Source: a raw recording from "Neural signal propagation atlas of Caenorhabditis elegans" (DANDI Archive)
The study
The authors activate single head neurons one at a time with light while imaging calcium across the head, to map how activity passes between neurons and compare this with the anatomical wiring.

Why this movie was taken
It is one excerpt of many similar recordings, not chosen for its content. Worm 24 is an immobilized, awake L4 larva, wild-type background (strain not given), with nuclear GCaMP6s (brighter = more calcium) and the light-activated actuator GUR-3/PRDX-2 throughout its neurons. Small spots are neuronal nuclei; much larger blobs are probably not neurons. Left: fluorescence. Right: dF/F against the first 7 s, orange up, blue down, saturating at ±100%, each frame averaged with the one before. Each frame is a maximum projection of about 25 planes, so depth is lost; 2 volumes/s, 0 to 59.01 s, 119 frames. A two-photon pulse is aimed at an unidentified neuron at 7.7-8.2 s (30% from left, 62% from top of each panel). The ring appears 3 s before a pulse, red during it; it is also drawn in the last frame, without explanation. A flash only during the pulse can be artefact. No motion or bleaching correction; movement gives paired orange and blue edges. Scale not recorded; orientation may be rotated or mirrored.

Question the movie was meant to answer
Does calcium change in the targeted neuron or in other head neurons after the pulse, and if so where, when and in which direction?

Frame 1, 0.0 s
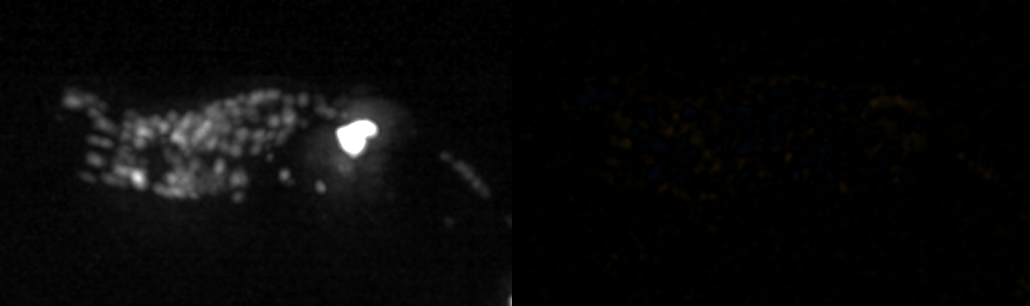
The head ganglia of this L4 worm are at rest before the pulse. Its neurons, packed around the pharynx and nerve ring, communicate through chemical synapses, gap junctions and released neuropeptides. Most *C. elegans* neurons are known to signal with graded voltage changes, and voltage-gated channels turn depolarization into calcium entry. Nuclear GCaMP6s reports that calcium once it reaches the nucleus, so the readout is slower than the electrical event and shows inhibition only if resting calcium is high enough to fall.

The many small, closely packed spots are neuronal nuclei, each marking one cell. A sparser line of nuclei well away from the cluster may belong to a nerve cord. The saturated blob is probably not a neuron, so its glow should not be read as activity. Nuclei differ in brightness, which could reflect resting calcium, reporter expression or overlap in depth.

At 7.7 s, light will drive GUR-3/PRDX-2 in one targeted neuron near the edge of the ganglia, testing whether its excitation raises or lowers calcium in others. For now dF/F shows only faint, mixed fluctuations, with no nucleus clearly departing from baseline. This frame belongs to the baseline period itself, so it cannot rule out ongoing spontaneous activity.

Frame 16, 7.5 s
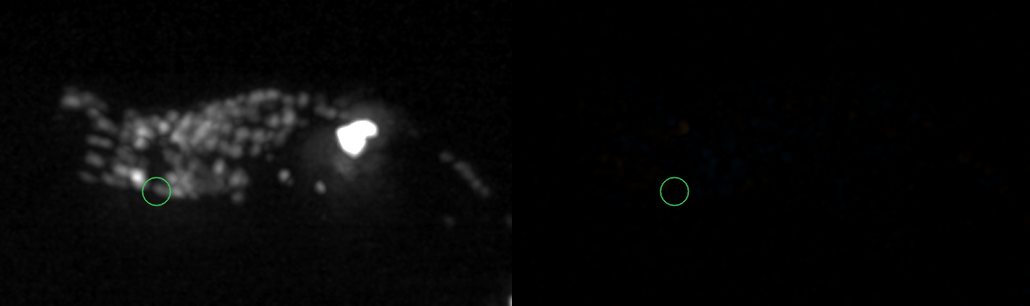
The head neurons stay close to their resting calcium levels right up to the pulse. Over seven seconds dF/F shows only weak, scattered flickers that do not persist, so no large spontaneous transient swept the ganglia. Slow or small activity could still be hidden, because this window largely defines the baseline. The faint rise in one nucleus across the ganglia from the target at 7.5 s is too small and brief to call an event.

The absence of a progressive rise also suggests that imaging light is not increasingly driving GUR-3/PRDX-2, although constant weak activation would go unseen. Nuclei hold their positions without paired edges, as expected of an immobilized worm.

The target site lies at the ganglion margin, over the end of a dim, elongated nucleus beside a much brighter one. That dim nucleus has more room to report a calcium rise than a fall. Its crowded surroundings, with depth collapsed, mean a nearby response need not belong to the targeted cell.

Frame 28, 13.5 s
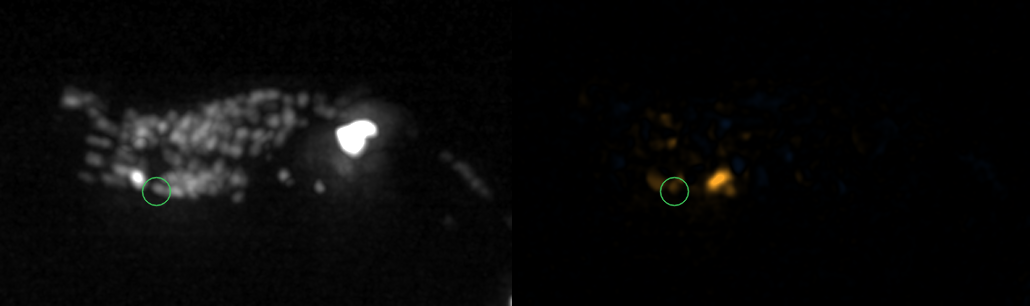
The stimulated site responds weakly, and a stronger calcium rise follows in other neurons of the same ganglion. By 8.5 s calcium is modestly up at the target and at the bright nucleus beside it. Both stay up through 13.5 s, at roughly +20-25%, well after the light ended, so this is not just a pulse flash. GUR-3/PRDX-2 probably depolarized one or both cells; overlap in depth prevents separating them.

Around 10.5 s, a small group of nuclei farther along the ganglion margin starts to rise. One then climbs steadily to more than double its resting signal, while its neighbour levels off near +60%. The lag of more than two seconds argues against direct light activation. It fits slow, graded recruitment through synapses, gap junctions or peptides, plus delay in nuclear calcium, but one pulse cannot exclude a spontaneous event.

Calcium also seems to fall in some cells. A well-separated nucleus beside the strong responder starts to dim by 10-11 s and has lost about 20% by 13 s, and a few bright nuclei deeper in the ganglia dim by 10-20%. The tissue has moved by only a few percent of a nuclear width, too little to explain this. Inhibition, or withdrawal of tonic input, is possible; so is a spontaneous change.

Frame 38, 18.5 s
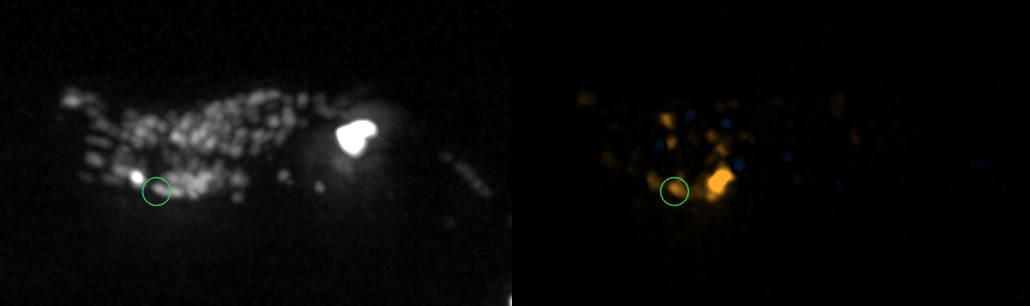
The targeted neuron's calcium is now climbing more than five seconds after the light ended, while the strong responder approaches a plateau. The dim, elongated nucleus at the target brightens from 13.5 to about 16 s and stays clearly raised at 18.5 s, at about +75%. Its bright neighbour holds a modest rise without joining this climb, so the two signals now look like separate cells. The late rise could reflect prolonged GUR-3/PRDX-2 signalling, slow calcium entry reaching the nucleus, or feedback from recruited neurons; this single trial cannot choose between them.

The strong responder passes the +100% display limit, but its unclipped fluorescence shows a steep climb to roughly 3.5 times baseline by 15 s and little gain after that. Such a plateau suggests lasting depolarization in which calcium entry and removal nearly balance. Its first-recruited neighbour is no longer rising, while the nucleus bordering it toward the target has joined and roughly doubled.

Two spots deeper in the ganglia, across from the target, also strengthen, one by more than half. Tissue movement is still far smaller than a nucleus, so these are probably real calcium rises, evoked or spontaneous. The nucleus dimming beside the strong responder stays low without clearly deepening; a calcium decrease is likely, but synaptic inhibition remains unproven.

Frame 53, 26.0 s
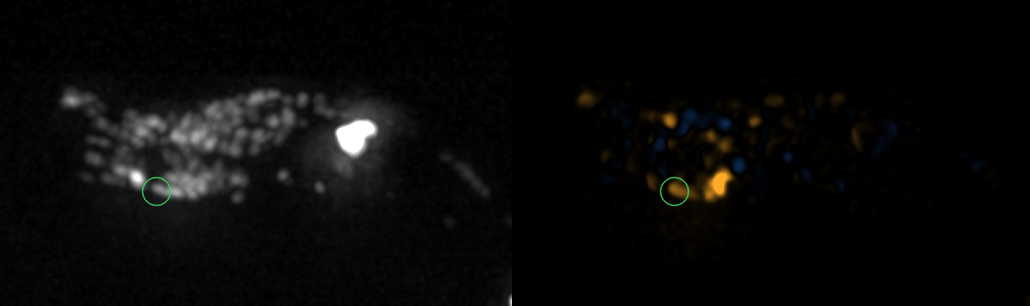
The main responders crest almost together and then begin to recover. The strong responder peaks at about 19-21 s, near four times baseline in its unclipped fluorescence, and by 26 s has already fallen to roughly three times baseline. The nucleus bordering it peaks around 21-23 s. At the target, calcium rises until about 21-23 s, some 14 s after the pulse, to a little over double, then weakens by 25-26 s without returning to baseline. The bright neighbour's modest rise also fades, and its nucleus is visibly dimmer. Crests this close fit shared drive or reciprocal excitation as well as a one-way relay, since the target reaches its maximum no earlier than the cells it may have recruited.

Other neurons change lastingly. A nucleus across the ganglia from the target has doubled its signal, while the nucleus beside the strong responder has dimmed by about a third and several deeper nuclei by similar amounts. The large, probably non-neuronal blob has faint opposing edges, but the tissue has shifted by less than a tenth of a nuclear width. That is too little to produce these changes, so calcium probably rises in some cells and falls in others. Synaptic inhibition is one explanation for the falls; spontaneous state changes are another, since most interneurons are known to show them in immobilized worms (PMC6158224).

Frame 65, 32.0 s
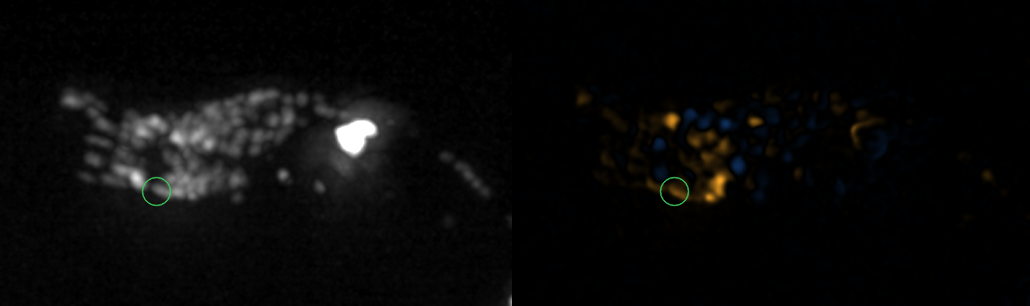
The strong responder keeps recovering, about 20 s after the light ended. Its calcium falls from roughly three to two times baseline between 26 and 32 s, so by about 31 s it has lost half of its peak rise. Calcium clearance is therefore probably outpacing entry as depolarization wanes. The smaller nucleus bordering it stays about doubled until 30 s, so the response now resolves into at least two cells with different decay.

The targeted neuron does not recover smoothly: its calcium holds at a plateau near +80% to about 31 s, then looks weaker at 32 s. That slow decay could reflect lingering GUR-3/PRDX-2 signalling or sustained recurrent input.

Deeper in the ganglia, one nucleus stays doubled and another, farther along, has newly doubled. The nucleus beside the strong responder goes on dimming and has now lost almost half its signal, and several bright nuclei deeper in the ganglia have lost a third or more. The blob's opposed edges show a slow tissue shift, but it is still only about a tenth of a nuclear width, and isolated nuclei nearby keep their brightness, which argues against general bleaching. A real calcium decrease in these cells is therefore likely, though its synaptic origin is unproven.

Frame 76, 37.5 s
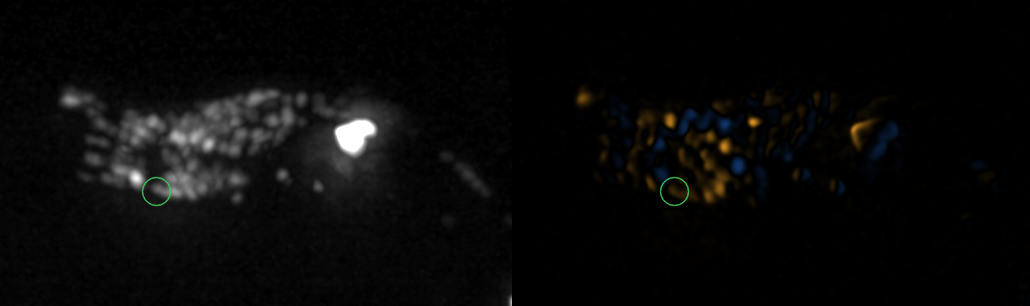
Both main responses are now running down together: calcium is returning toward baseline in the strong responder and, less smoothly, in the targeted neuron. The strong responder falls from about twice baseline at 32 s to roughly +75% by 37.5 s, as does the smaller nucleus bordering it. Calcium removal is probably outpacing entry as depolarization fades. The target rebounds at 33 s and again at 35.5-36 s before reaching its weakest level of this interval, near +35%. Its bright neighbour has lost its rise and is back around resting brightness.

A nucleus deeper in the ganglion, beyond the strong responder, brightens to about +60-75% and stays raised. The large blob's opposed edges have sharpened as the tissue shift grows, but that shift is well under a quarter of a nuclear width and could not brighten a nucleus this much. Late recruitment or spontaneous activity is more likely.

The nucleus beside the strong responder keeps losing signal, to less than half its starting level, while the responder itself recovers. Its calcium therefore does not follow the responder's activity as simple, ongoing inhibition by that cell would predict. Inhibition from another source, a slow after-effect or a spontaneous switch to a low-activity state all remain possible.

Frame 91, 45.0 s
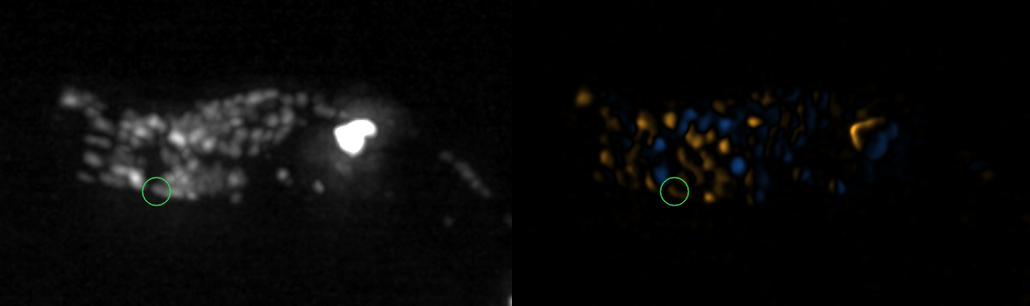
The strong responder has nearly completed its recovery: its nuclear calcium falls from moderately raised at 37.5 s to a faint, diffuse remnant by 42.5-45 s, about 35 s after the light ended. Its depolarization has probably ended, leaving pumps and exchangers to clear residual calcium. The smaller bordering nucleus stays distinctly raised, by about half, and is now the clearer of the two, supporting separate cells with different decay.

The targeted neuron does not settle. It strengthens to about +40% around 40-41 s, then returns to a weak, flickering elevation, so this is not a second response. Residual GUR-3/PRDX-2 signalling or weak recurrent input could sustain it.

Deeper in the ganglia, one nucleus that had stayed near baseline for most of the recording brightens by more than half from about 40 s and remains raised. The tissue shift would change it by only a few percent, so its calcium probably rises, but more than 30 s after the pulse a spontaneous onset is at least as likely as late recruitment. The nucleus beside the strong responder has nearly levelled off about 60% below its starting signal. It stays low as the strong responder nears baseline, which weakens the case for continuing inhibition by that cell.

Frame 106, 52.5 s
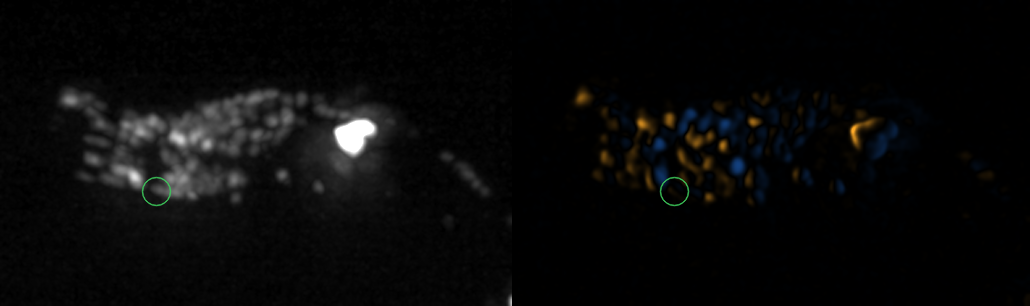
The targeted neuron's calcium has now almost returned to baseline, about 43-45 s after the pulse. Its weak elevation thins between 46 and 50 s, is barely detectable at 51 s, and leaves only a flicker-sized trace at 52.5 s. Any remaining GUR-3/PRDX-2 signalling or recurrent input is therefore probably too weak to outpace calcium removal. This makes a permanently shifted baseline a less likely explanation for the earlier lingering signal.

The strong responder's diffuse remnant fades further. The smaller nucleus bordering it also weakens unevenly but stays raised, so it is the slowest of the three to recover. Slow clearance or continuing input could explain that delay.

Elsewhere, the cells keep the levels they had taken up: several deeper nuclei remain bright, and one that brightened around 40 s gains a little more. The nucleus beside the strong responder is now about two-thirds below its starting signal. The large blob's opposed edges show a lasting tissue shift, which distorts the rims of nuclei but is too small to make a nucleus appear or vanish. This cell's fall persists with both main responses nearly gone, so neither cell's elevated activity can be what sustains it directly.

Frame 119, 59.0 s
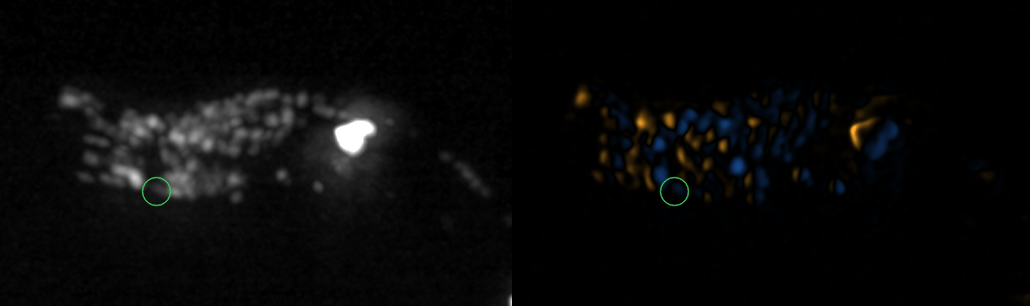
The evoked activity has now run its course, with calcium back near or below baseline in the target and the strong responder by about 51 s after the pulse. The strong responder's remnant is gone. The smaller nucleus bordering it wavers, then fades to a trace by 59 s, so its slow recovery was probably prolonged calcium entry or clearance rather than a fixed displacement.

The targeted neuron's last elevation gives way to a weak decrease from about 54 s, reaching 20-25% at 58-59 s. A small undershoot after prolonged activity is possible. Fading glow from its bright neighbour, which has itself sunk below its starting brightness, could account for part of it.

Elsewhere, raised and lowered nuclei keep their levels. The nucleus beside the strong responder ends about 70% below its starting signal, a loss too large for the small tissue shift and not shared by isolated nuclei, so its calcium probably fell; movement in depth cannot be fully excluded, and inhibition is unproven. Overall, the target's calcium rose and a neighbouring group followed within seconds, consistent with slow signal propagation, while other head neurons rose or fell lastingly. This single trial cannot establish causation or a direct connection.

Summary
Head neurons of this L4 worm communicate through synapses, gap junctions and neuropeptides, and graded depolarization admits calcium that nuclear GCaMP6s reports with a delay. From 0 to 7.5 s the ganglia stayed near resting calcium. After light was aimed at one neuron at 7.7-8.2 s, calcium rose modestly at the target and in its bright neighbour by 8.5 s and outlasted the light, probably because GUR-3/PRDX-2 depolarized one or both cells. From about 10.5 s a small group farther along the ganglion margin rose. One cell became the strongest responder, reaching about 3.5 times baseline by 15 s and nearly four times at 19-21 s, while the target climbed more slowly and peaked at about 21-23 s, a little over double. The strong responder then recovered from about 22 to 45 s, the target by about 52 s, and the smaller nucleus bordering the strong responder by 59 s. Clearance presumably overtook calcium entry as depolarization waned. Meanwhile other head neurons changed lastingly: several deeper nuclei brightened, some doubling, while others dimmed. A tissue shift of about a fifth of a nuclear width by the end distorted their rims but is too small to explain these changes.

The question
Partly answered. Calcium increased at the targeted site from 8.5 s, with a clear, larger rise by 18.5 s. It also increased in a neighbouring group from about 10.5 s: the 13.5 s frame shows the strong responder already exceeding the target, and the 32.0 and 45.0 s frames show its decay. These rises are too large and compact for the displacement seen, and they outlast the light. The order fits propagation from the target, but one pulse cannot exclude spontaneous activity, off-target excitation or an indirect route. Decreases also occurred: a nucleus beside the strong responder dimmed from about 10-11 s and lost about two-thirds of its signal, and a few deeper nuclei lost 40-60%. Isolated nuclei kept their brightness, so bleaching and sideways movement are poor explanations. Movement in depth and spontaneous state changes, which are common in immobilized worms (PMC6158224), are not excluded, so inhibition is not established.

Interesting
1. The strong responder outgrew the target and crested at nearly the same time or slightly earlier, although it started later. This could mean amplification with reciprocal excitation, a shared drive, or simply different resting brightness or calcium channels. The timing is fairly certain, the mechanism is not. Repeated pulses, identified cells and synapse- or peptide-release mutants would test it.

2. The target peaked some 14 s after the pulse. Lingering GUR-3/PRDX-2 signalling, slow nuclear calcium or recurrent input could explain this. The delay is moderately certain, though overlap in depth could mix cells. Pairing cytoplasmic with nuclear GCaMP and repeating the pulse with transmission blocked would separate these.

3. A nucleus beside the strong responder dimmed from about 10-11 s, lost about a third of its signal by 26 s and about two-thirds by 52 s, and stayed low after the evoked rises had faded. It could be lasting inhibition, loss of tonic input, a spontaneous switch to a low state, or movement in depth. Confidence in a real calcium fall is moderate to good; in inhibition by the stimulated pathway, low. Tracking in three dimensions, a calcium-insensitive red nuclear marker and no-pulse controls would test it.

